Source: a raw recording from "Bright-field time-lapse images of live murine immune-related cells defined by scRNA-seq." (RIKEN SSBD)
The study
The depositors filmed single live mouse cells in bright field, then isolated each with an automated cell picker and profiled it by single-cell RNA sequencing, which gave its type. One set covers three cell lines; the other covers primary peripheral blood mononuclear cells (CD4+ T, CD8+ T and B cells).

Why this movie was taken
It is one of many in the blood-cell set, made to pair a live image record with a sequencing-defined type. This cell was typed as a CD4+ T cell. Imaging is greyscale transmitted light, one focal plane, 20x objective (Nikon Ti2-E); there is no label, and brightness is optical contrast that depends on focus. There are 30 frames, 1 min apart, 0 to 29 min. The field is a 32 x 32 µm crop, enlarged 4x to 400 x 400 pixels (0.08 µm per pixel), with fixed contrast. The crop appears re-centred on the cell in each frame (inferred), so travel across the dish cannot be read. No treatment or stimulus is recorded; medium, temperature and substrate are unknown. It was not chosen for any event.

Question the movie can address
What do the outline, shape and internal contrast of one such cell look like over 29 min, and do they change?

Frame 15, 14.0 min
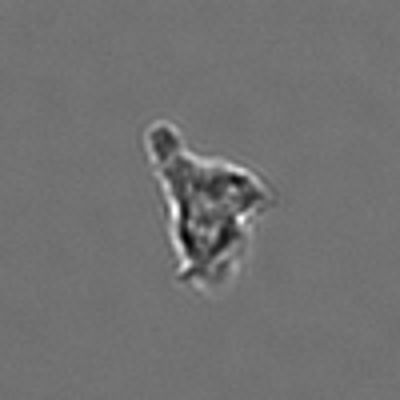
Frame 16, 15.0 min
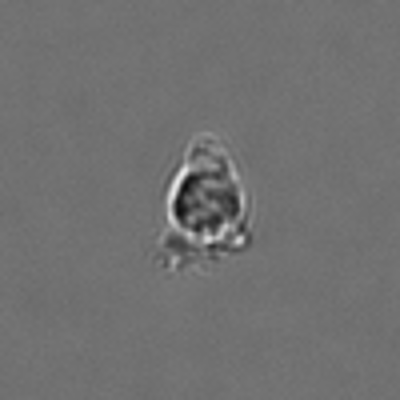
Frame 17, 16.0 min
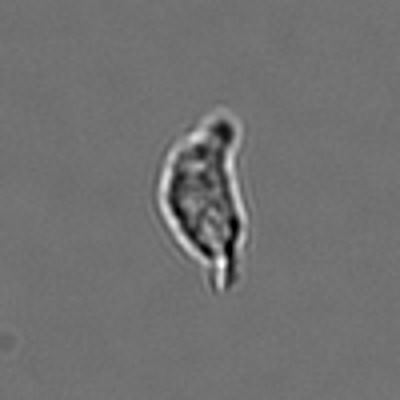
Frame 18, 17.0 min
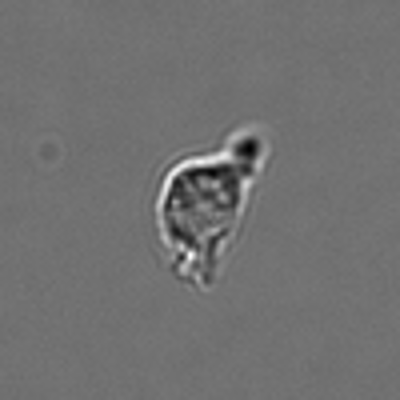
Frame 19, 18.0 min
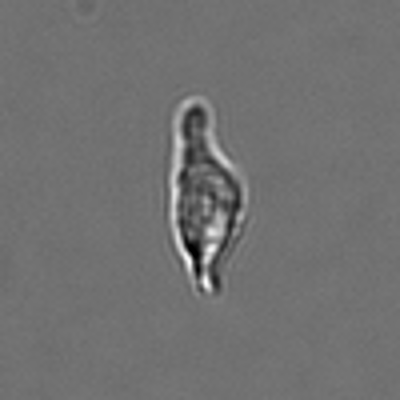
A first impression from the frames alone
Fan and spike may be one flat lamella seen face-on and edge-on as the cell rolls about its long axis. The leading end switches within one frame between a broad low-contrast fan or ragged margin (17, 19, 21 min) and a narrow, straight, strongly refracting spike with dark borders (16, 18, 20, 28 min). A fainter version, a cleft running into a spike, appears at 13 min. The notes explain this as sheet pleating under contraction. A rival is that a persistent sheet tips upright or the whole cell rolls, so the sheet is seen edge-on. This would account for the narrower body at 16 and 18 min (about 5 µm, against 6-7 µm at 17 and 19 min), the sharp spike, and continued travel without a visible fan. A rolling or upright front would imply weak flat contact with the dish and a more three-dimensional gait. Rolling, upright ruffling and pleating are all inferences; one focal plane cannot separate them.

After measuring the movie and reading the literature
T cell front flips between spike and fan
The front of one crawling mouse T cell was a narrow bright spike in 4 of 30 one-minute frames and a broad ragged fan in others; the film gives no clear sign that the whole cell rolls over, and short-lived upright or folded membrane sheets, already known in crawling white blood cells, could explain it.

What cannot be tested comes first: one focal plane at one frame a minute cannot tell an upright sheet from a fold, or follow a sheet between frames. The rolling idea made one testable prediction, a narrower body in spike frames, and that was not borne out overall.

What is seen. This CD4+ T cell keeps a dark knob, the presumed uropod, at one end. In 4 of 30 frames (16, 18, 20, 28 min) the opposite end is a narrow bright spike; at 17, 19 and 21 min it is a broad ragged margin. A score made without choosing frames by eye ranks these four within its top six, with similar bright folds at 2 and 7 min, before the stated window. A stronger ridge goes with a narrower front and a longer cell.

Body width. Spike frames differ from the other 26 by -0.35 um (interval -1.22 to 0.52) or +0.05 um (-0.30 to 0.41), depending on the measure. The inscribed circle would find a 1 um narrowing with 95% power, mid-body width with only 51%. Some results lean the other way: 18 min is narrower than 17 min and 28 min narrower than both neighbours, and the eight strongest ridges have slightly narrower bodies (p = 0.09). A small narrowing, or roll of a round body, remains possible.

One lamella or several? In 2 of 4 spike frames (20 and 28 min) a spike lies beside another lobe or ragged margin, so a single rigid sheet does not suffice there; at 16 and 18 min no second lobe is seen. Front width and area have no positive memory over one minute while body width has some, which fits short-lived sheets but also one quickly moving sheet. The spike's 0.7-1.0 um width is near the pixel limit and occurs in fan frames too, so it identifies nothing.

Other cells. A spike was seen in 2 of 5 other movies, one clear frame each, in the two polarised cells (one CD4+, one CD8+), and in none of three non-polarised cells viewed at half their frames.

Explanation, inferred. The nearest paper opened shows crawling HL-60 cells making thin free-standing sheets and rosettes that last about a minute, mostly off the coverslip (PMC5614560). Mouse CD8+ T cells in matrix cycle through front-widening about every 100 s (PMC9090490). Short-lived sheets, upright or folded, suffice at about 0.7; folding gains some support because the front narrows as the cell lengthens. New here is only the bright-field appearance in three primary T cells. The record says nothing of it, and no linked paper was found.

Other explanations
(1) One persistent sheet with whole-cell roll: about 0.08. For: an edge-on sheet would look like a spike; 18 and 28 min have narrower bodies than a neighbouring fan frame; the top eight ridge frames trend narrower (p=0.09). Against: no width difference overall (inscribed circle CI -0.30 to 0.41 um); two sheets or folds at 20 and 28 min. A body round in section could roll without changing width, and narrowing below about 0.5 um would be missed.

(2) Pleating or retraction of the front under elongation or contraction: 0.33, counted inside the best explanation. For: front narrower as the cell lengthens (rho -0.59), which favours folding and could equally give the narrower bodies at 2, 7 and 18 min. Nothing decisive against.

(3) Focus or lens effect alone: 0.10. For: bright patches with dark rims also occur on the body (25 min; plate8_6 at 3, 16, 17 min). Against: the uropod keeps its dark core and bright halo in spike frames, and front width changes too.

(4) Rod-like protrusion (retraction fibre, thick filopodium): 0.12. For: shape. Against: none measured; the end opposite the uropod makes a retraction fibre less likely.

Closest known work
Nearest: PMC5614560 (passages opened; Fritz-Laylin et al., eLife 2017). Same: crawling leukocytes make thin free-standing sheets and multi-sheet rosettes, many moving front to back or side to side and mostly off the coverslip, about 60 s lifetime, hard to see in 2D projections; similar planar protrusions on fixed Jurkat T cells by SEM. Differs: HL-60 with fMLP, fluorescence lattice light-sheet. 
PMC9090490 (passages opened; Cavanagh et al. 2022). Same: primary mouse T cells cycling in shape about every 100 s with front-widening. Differs: CD8+ effector cells in 3D matrix, rotation-invariant descriptor. 
PMC3817791, PMC11507850, PMC6158345, PMC3212573: search abstracts only. One search for T cells rolling about the long axis found no report. 
Left as new: only the bright-field appearance in three primary mouse T cells (two CD4+, one CD8+).

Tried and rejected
Body width by three methods with a squeeze control and power estimate: no overall link, small narrowing not excluded. Eye-free ridge score: confirms the spikes, also flags 2 and 7 min, and gives a weak narrowing trend in the top eight (p=0.09). Ridge FWHM as a sheet signature: rejected, fan frames give the same. Body contrast sign as a height gauge: rejected, mixed with lens effects. Splices or repeats: none noticed by eye; not tested pixelwise. Clipping: small areas, peaks only. Could processing make the switch? Bicubic enlargement from 0.32 um pixels smooths and limits spike width, and a single focal plane can make or hide bright contrast. Re-centring moves the crop, not the shape. No averaging and no dropped frames are recorded. The uropod opposite the front keeps its look in spike frames, so processing or refocus alone is unlikely, but fine brightness of the spike is not trustworthy.

